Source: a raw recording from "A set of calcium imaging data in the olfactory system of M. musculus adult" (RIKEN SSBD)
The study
The authors use in vivo two-photon GCaMP imaging of sensory neurons, their axon terminals in olfactory bulb glomeruli, and mitral/tufted cells, to compare activity during nasal airflow and during odors at several dilutions.

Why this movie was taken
It is one trial of a series on the same kind of strip that also includes odor trials (e.g. benzaldehyde). Here the stimulus is an increase in nasal airflow (rates unknown), with artificial sniffing at about one cycle per 0.6 s (inferred). The tissue is olfactory bulb glomeruli, probably mitral/tufted cell dendrites (inferred); GCaMP variant and genotype are not recorded. Both panels show the same 461 x 24 µm strip. Top, gray: fluorescence at fixed contrast, lightly smoothed. Bottom: dF/F against the mean of 36-41 s; black no change, red +30%, yellow +80%, white +150% or more, blue -25%, cyan -50%. There are 271 frames, 0.103 s apart, each the mean of 3 scans (about 6 frames per sniff), covering 36.0-63.9 s of a 70 s recording. Stimulus times are not recorded; onset at about 43 s is inferred from other trials, and the offset is unknown. Motion and bleaching are uncorrected, so drift can mimic dF/F changes.

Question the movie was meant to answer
Does calcium signal along the strip change when nasal airflow is increased, and if so where, when and in which direction?

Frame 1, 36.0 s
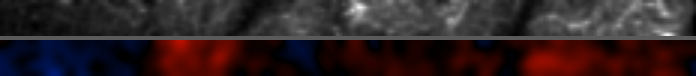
The mitral and tufted cells of the olfactory bulb send dendritic tufts into glomeruli, where they receive glutamate from sensory axons that all express the same odorant receptor. This strip probably cuts through the tufts of several neighbouring glomeruli: patches of textured, filament-rich neuropil separated by dark gaps. GCaMP reports their calcium, which rises with synaptic drive and spiking, while periglomerular and short-axon cells can inhibit them. From other work, olfactory sensory neurons also respond to air pressure (PMC8007577), so airflow alone can drive glomeruli in time with sniffing. The experiment asks whether stronger airflow excites, suppresses or leaves each glomerulus unchanged.

The tissue is now at rest before the inferred onset, but it is not silent. Calcium is modestly raised, by roughly 10-20%, in one patch next to the dimmest end of the strip and in part of the bright, filament-rich patch at the other end. The middle neuropil is near its mean, and the dimmest end sits slightly below it. Because the rises roughly follow the tissue patches, they probably reflect ongoing glomerular activity, perhaps one phase of the artificial sniff; a single frame cannot show rhythm, and slight tissue drift could contribute.

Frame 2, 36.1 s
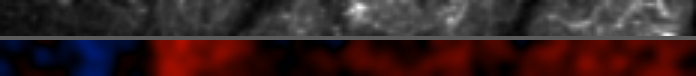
The glomerular tufts stay in much the same resting state over this tenth of a second, with no clear new event. The patch beside the dimmest end keeps its calcium about 15% above its mean, with the same abrupt border against that end. A signal that persists within one border fits a single glomerulus whose tufts share sensory input, and GCaMP, which typically takes hundreds of milliseconds to decay, would hold it up between frames anyway.

In the middle neuropil, calcium edges up by a few percent, while the filament-rich patch at the far end loses its strongest spot and becomes more evenly raised, averaging about 10%. These steps could be part of a sniff-locked rise, but they are no larger than frame-to-frame flicker, so they need to recur with the sniff to count. At the dimmest end the below-mean spots change place, which suggests photon noise on a weak signal rather than inhibition of particular dendrites.

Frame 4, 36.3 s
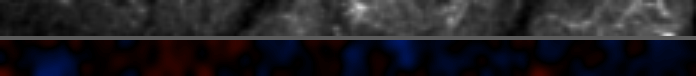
The glomerular tufts are losing calcium together, as expected if an excitatory bout has ended and pumps and exchangers are clearing the calcium. Over about 0.2 s the patch beside the dimmest end falls in two steps from about 15% above its mean to only slightly above it. The middle neuropil and the filament-rich far patch slip from about 7-10% above to just below theirs. The dimmest end shows no matching fall.

This is probably the falling phase of a sniff-locked cycle, with weak sensory drive in many glomeruli and the strongest in one, but the rise must return about 0.6 s later to support that. The fall is faster than my earlier note implied, so the indicator may be a fast variant. Alternatively, slight focus movement with breathing could dim several patches at once; the filaments hold their lateral position, which does not exclude it. A shared decline gives no specific evidence of inhibition.

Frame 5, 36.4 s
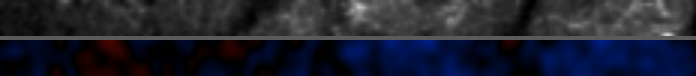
The mitral/tufted tufts in the middle and far glomerular patches keep losing calcium, probably approaching the trough between sniff-driven inputs. The filament-rich far patch, near its mean a tenth of a second ago, is now about 7% below it almost throughout, and the middle neuropil has dropped to about 5% below. The patch beside the dimmest end is still falling too, but from its higher start it only reaches its mean. The three patches therefore decline together from different levels, as a shared sniff input of unequal strength would produce.

Falling below the mean does not require inhibition: the reference averages peaks and troughs, so a glomerulus resting between inputs should read negative. Local inhibition could still deepen the dip. The dark gap between the middle and far patches falls much less, which argues mildly against a uniform loss of light, though a small focus shift remains possible. A return of calcium within the next few tenths of a second would favour sniff-locked drive.

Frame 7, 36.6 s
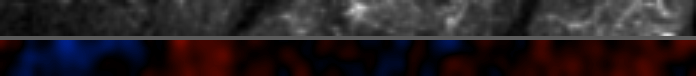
The tufts in the far filament-rich patch are refilling with calcium, probably as the next airflow-driven volley of sensory input arrives. Their signal stays slightly below its mean for a tenth of a second, then climbs within the next tenth to about 5% above it across nearly the whole patch. The middle neuropil only recovers to near its mean, while the neuropil just before the first dark gap rises slightly more, to about 7%. This return comes about half a second after the earlier raised state, roughly the period expected of a sniff rhythm, but one cycle cannot establish it.

The dim neuropil at the opposite end instead sits about 3-4% below its mean for two frames. That is within the flicker of its weak signal, so it shows neither inhibition nor a different sniff phase. A small focus shift could still contribute to the changes elsewhere.

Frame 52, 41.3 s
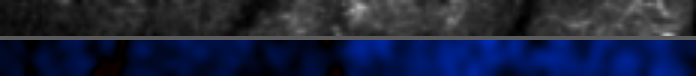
The glomerular tufts have kept cycling at rest, before the inferred airflow onset, and the rhythm is now convincingly sniff-locked. Calcium in the far filament-rich patch has peaked about every 0.6 s since 36.6 s, swinging by about 14 percentage points. In the latest cycle it rises from about 8% below its mean to 3% above within 0.2 s and is 10% below by 41.3 s. The middle neuropil and the patch beside the dimmest end turn with it, within a frame, through roughly half that swing. That is what a sensory input shared by every sniff but stronger in some glomeruli would produce. The dimmest end only wavers by a few percent; its small rise comes about 0.2 s later, but one weak cycle cannot show a true lag.

The middle neuropil also drifts: it was near its mean earlier but now stays about 5-13% below it throughout the cycle. Its tonic drive may have declined, or local inhibition may have increased. However, the deepest loss sits on its brightest structures, so a slight focus shift is also plausible; bleaching alone should affect neighbouring patches more equally. This lower baseline should not be counted as an airflow response.

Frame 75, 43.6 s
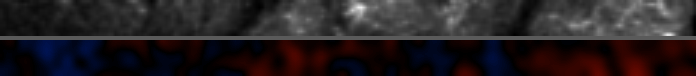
The glomerular tufts keep their sniff rhythm around the inferred airflow onset, with no response yet that stands out from rest. Calcium in the middle neuropil between the narrow dark gaps returned to its mean near 41.6 s, slid again to about 13% below at 43.0 s, then climbed back to near its mean by 43.4-43.6 s. Stronger airflow could be adding sensory drive, but the same patch had just recovered without it, so slow spontaneous wandering of its baseline or a focus shift explains this as well.

The filament-rich far patch rises from about 6% below its mean to roughly 10% above at 43.3 s, falls just below by 43.5 s, then refills. This peak is no larger than the two before it, so sniff-driven input has not yet grown. The dim end is slightly raised at 43.0-43.3 s and falls by 43.5 s, within the range of its resting flicker. No glomerulus yet shows sustained excitation above rest.

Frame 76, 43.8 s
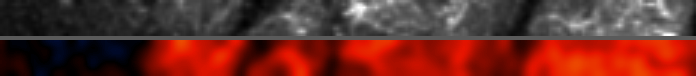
Mitral/tufted tufts in most of the strip now take up calcium together, the first clear excitation above rest and probably the first strong volley driven by the increased airflow. Within a single tenth of a second, signal jumps from near the mean to about 30% above it in the filament-rich far patch, nearly as high in the patch beside the dimmest end, about 22% in the middle neuropil and about 20% in the small patch with the arched process. The step is much larger than earlier sniff peaks but falls on the rising phase of the running sniff rhythm, so stronger flow may be amplifying an ordinary sniff input. Pressure-sensitive sensory neurons could recruit many glomeruli at once.

The dimmest end stays near its mean, behind the same abrupt border, and the dark gaps rise less. This argues against a general gain in light; a focus shift is less likely because the filaments brighten in place. That end may receive little airflow drive or express little GCaMP. Whether the excitation lasts beyond one sniff is still open.

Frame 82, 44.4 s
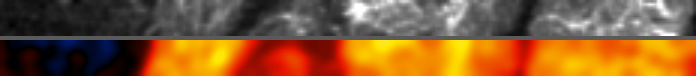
The airflow-driven excitation now outlasts a single volley: the responsive glomerular tufts hold raised calcium into the start of the next cycle. Calcium more than doubles its 43.8 s rise, peaking at 44.0 s at about 70-75% above the mean in the far filament-rich patch and the patch beside the dimmest end. It sags to roughly 50% by 44.3 s, then turns upward by about 10 percentage points in all three strong patches at 44.4 s, probably the next sniff input arriving before calcium has cleared. Even this trough exceeds the resting peaks, so sniff-locked inputs may be summing on a sustained drive, though slow clearance or GCaMP decay after one large volley could also keep it high.

The middle neuropil peaks slightly lower but sags less, while the small patch with the arched process stays weaker, about 25-35%, and is already lower than at its first peak. Such differences suggest glomerulus-specific sensitivity or inhibition. The dimmest end remains near its mean, with no airflow response or clear suppression.

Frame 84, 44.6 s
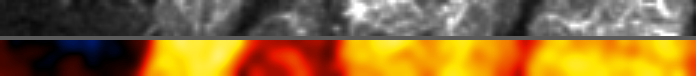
The responsive tufts take a second calcium load before clearing the first, so the increased airflow is probably delivering repeated sniff-locked volleys. In the patch beside the dimmest end, calcium jumps within a tenth of a second from about 65% to 85% above its mean, then nearly levels off. The far filament-rich patch climbs from about 60% to 75%. This comes about 0.6 s after the 44.0 s peak, one sniff period, and slow decay after a single volley cannot produce a new rise.

The glomeruli do not refill equally. The patch beside the dimmest end clearly exceeds its first peak, the middle neuropil passes its own by only about 5 percentage points, and the far patch roughly matches its own. The small patch with the arched process stays near 25-30% with barely any second rise, perhaps because of weaker sensory input or local inhibition. Summation could explain the growth in the first, but one extra cycle cannot show a trend. The dimmest end remains unresponsive, with only shifting flicker around its mean.

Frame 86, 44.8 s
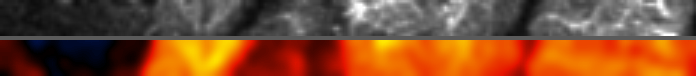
The responsive tufts are clearing calcium after their second volley, so the sniff rhythm continues on top of the airflow response. Within 0.2 s the far filament-rich patch falls from about 75% to 50% above its mean, the middle neuropil from about 70% to 50-55%, and the patch beside the dimmest end from about 85% to 60-70%. A fall this quick suggests that slow GCaMP decay alone is not holding the signal up. The raised level more likely reflects each new input arriving before clearance is complete, possibly with some steady drive.

The far patch drops earliest, while the other two lose most of theirs in the second tenth of a second. This could mean later or longer sensory input there, and the patch beside the dimmest end keeps most calcium along its converging strands. The weak patch with the arched process slips towards 15-20%. The dimmest end still only flickers near its mean. Calcium everywhere else remains above resting levels, and the next inflow is due within a few tenths of a second.

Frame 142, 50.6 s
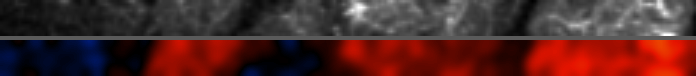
The excited glomeruli have lost much of their raised calcium level since 44.8 s but keep cycling with the sniff. The cycle-averaged level in the three strong patches has fallen by half by about 46-47 s and then declines more slowly, to roughly 10-20% above the mean. The far filament-rich patch still swings by about 20 percentage points per sniff, as in the latest cycle, where it drops to near 5% at 50.3 s and refills to 27% by 50.5 s. That is more than its resting swing and only slightly less than at the start, so steady drive has shrunk more than the sniff-locked input. Sensory adaptation or growing local inhibition could explain this; a simple end of the extra airflow should have taken the enlarged swing with it.

The weaker patches have parted from the rest. The small patch with the arched process lost its whole response by about 46 s. The dimmest end stepped down near 45 s, about a second after the excitation began, and has stayed about 5% below its mean while its neighbours remain raised. Bleaching should build gradually, so sustained lateral inhibition, for example by short-axon cells that link glomeruli (PMC7304284), fits better, but a small focus shift on so dim a signal is not excluded.

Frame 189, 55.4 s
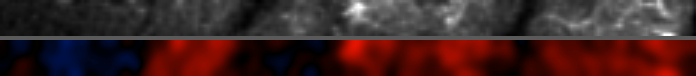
The responsive glomeruli have lost nearly all of the sustained part of the airflow response, while the sniff rhythm continues. At 55.0-55.1 s, calcium in the far filament-rich patch and the middle neuropil drops to about its mean, and the patch beside the dimmest end keeps only about 3% above. All three refill together to about 17-19% by 55.3 s, then begin to ease. Across this stretch the far patch has averaged a swing near 20 percentage points, still larger than at rest; the latest one, about 15, is close to resting size. The phasic sniff input has therefore outlived the steady drive, which suggests that stronger flow is still reaching the nose and that adaptation or inhibition has removed the sustained part. The patch beside the dimmest end regained calcium to about 35% near 51.7 s, so the decline was not smooth in every glomerulus.

The dimmest end stays about 5% below its mean, no deeper when its neighbours peak. It has been roughly level since it stepped down near 45 s, which makes bleaching a poor explanation. Inhibition that lasts across sniffs need not follow each peak, so a lateral effect remains possible, as does a small focus shift.

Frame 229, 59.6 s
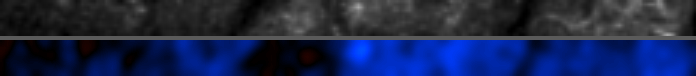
The glomeruli that airflow excited have now swung below rest, which probably means the stronger flow ended near 56 s and left them less active than before. Their last full sniff peak comes at 55.9-56.0 s; all three fall below their mean by about 56.2 s, reach 7-14% below within the next second and deepen more slowly after that. Around 59.5 s the far filament-rich patch lies 12-21% below its mean, the middle neuropil about 20% below and the patch beside the dimmest end 11-15% below. Even their sniff peaks no longer reach the mean, and the swing has dropped to half its resting size or less, with the far patch still cycling most visibly. Adapted sensory neurons, depressed transmitter release or lingering inhibition could each weaken the returning sniff input.

The weak patch with the arched process stays near its mean and the dimmest end climbs back towards its own, so uniform bleaching explains this poorly. The tissue has slid sideways by less than a micrometre and filaments dim in place; a focus shift remains possible, and the middle neuropil was already 5-13% below its mean before onset, so its undershoot is the least certain.

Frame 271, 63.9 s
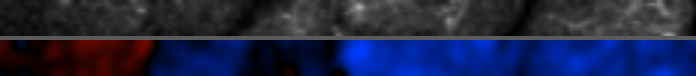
The glomeruli excited by airflow stay below rest more than 7 s after they fell, though sniff input still reaches them. Calcium in the far filament-rich patch climbs from about 16% below its mean at 63.4 s to 8% below at 63.7 s, then falls again. The middle neuropil follows, from about 19% to 11% below, so its sniff cycling is clearer than at 59.6 s, though the swings remain smaller than at rest. The patch beside the dimmest end sits about 6-10% below. Adapted sensory neurons or lingering inhibition could hold this floor down. The filament pattern in the middle and far patches now matches rest better while the deficit persists, so a focus shift alone explains it poorly.

The dimmest end goes the other way: its calcium passes above its mean near 60.3 s and has since moved between about the mean and 7% above, ending about 5% up and stopping at the same abrupt border. Release from inhibition by its quieter neighbours is possible, but with so weak a baseline slow tissue drift is not excluded. This recovery makes bleaching a poor explanation for its earlier deficit. The clearest airflow effect is therefore transient excitation of three patches, with a lasting undershoot less certain.

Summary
Mitral/tufted tufts in glomeruli probably receive sensory input with each artificial sniff, and GCaMP reports the resulting calcium. From 36 to 43.6 s three patches cycled weakly around rest, every 0.60 s and in step: the filament-rich far patch, the middle neuropil and the patch beside the dimmest end. At 43.7-43.8 s calcium rose abruptly in all three. It reached about 65-85% above the mean by 44.0-44.6 s, with new inputs arriving before clearance was complete. The patch with the arched process rose by about a third and lost its response by 46 s. The dimmest end did not rise; near 45 s it stepped about 5% below its mean.

The raised level fell by half by 46-47 s, then declined slowly, while sniff swings stayed at or above resting size. Near 56.1 s the three patches dropped together, were all below their mean by 56.2 s, lay 12-19% below around 59-60 s and were still about 8-16% below at 63.9 s, with sniff swings about half of rest or less. The dimmest end recovered and passed above its mean near 60 s. Stronger flow probably ended around 56 s, but its offset is unrecorded.

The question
Largely answered for this trial. Calcium changes where and when an airflow response is expected: three patches rise together at 43.7-43.8 s, far above their resting cycles, and the second rise at 44.4-44.6 s shows repeated input. The main direction is upward, strongest in the first second. Two decreases also appear: a small one at the dimmest end during the excitation, and a larger one in the excited patches after 56 s. In the benzaldehyde trial on this strip, the dimmest end shows a similar, slightly later dip and recovery, and the far patch again falls below rest from 56 s, so both decreases probably follow the stimulus rather than bleaching or chance drift. Movement linked to the stimulus is not excluded, and one trial without recorded stimulus times cannot prove that airflow caused each change. The dF/F values include detector offset, so they understate the true fractional changes, most of all in dim tissue.

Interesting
1. The sustained level fades faster than the sniff-locked swing: over 50-56 s the far patch still swings by about 20 percentage points, against 14 at rest. Adaptation may remove steady drive before phasic input. Confident of the pattern, unsure of the cause. Imaging sensory axon terminals under the same flow, with airflow recorded, would separate input adaptation from bulb inhibition.

2. Calcium falls below rest after excitation, and sniff swings shrink with it. The filament pattern recovers while the deficit persists, which argues against focus alone. Depressed transmitter release, adapted receptors or lingering inhibition could cause it. Moderately sure; a calcium-independent second fluorophore, longer recordings and local GABA receptor block would test it.

3. Airflow drives the three patches in step, within about 0.02 s over most of the response, whereas in the benzaldehyde trial they cycle about 0.1 s apart, one ahead of the far patch and one behind. Mechanical drive may reach all sensory neurons at once while odor timing depends on the receptor. One trial each, so low certainty; repeated trials and other odors would tell.

4. The dimmest end is not excited, beside a strong responder, and may be inhibited by it through short-axon cells that link glomeruli (PMC7304284). Benzaldehyde does not excite it either, so low GCaMP or weak sensory input remains possible. Low certainty; odors that activate that end, plus graded flow, would tell.

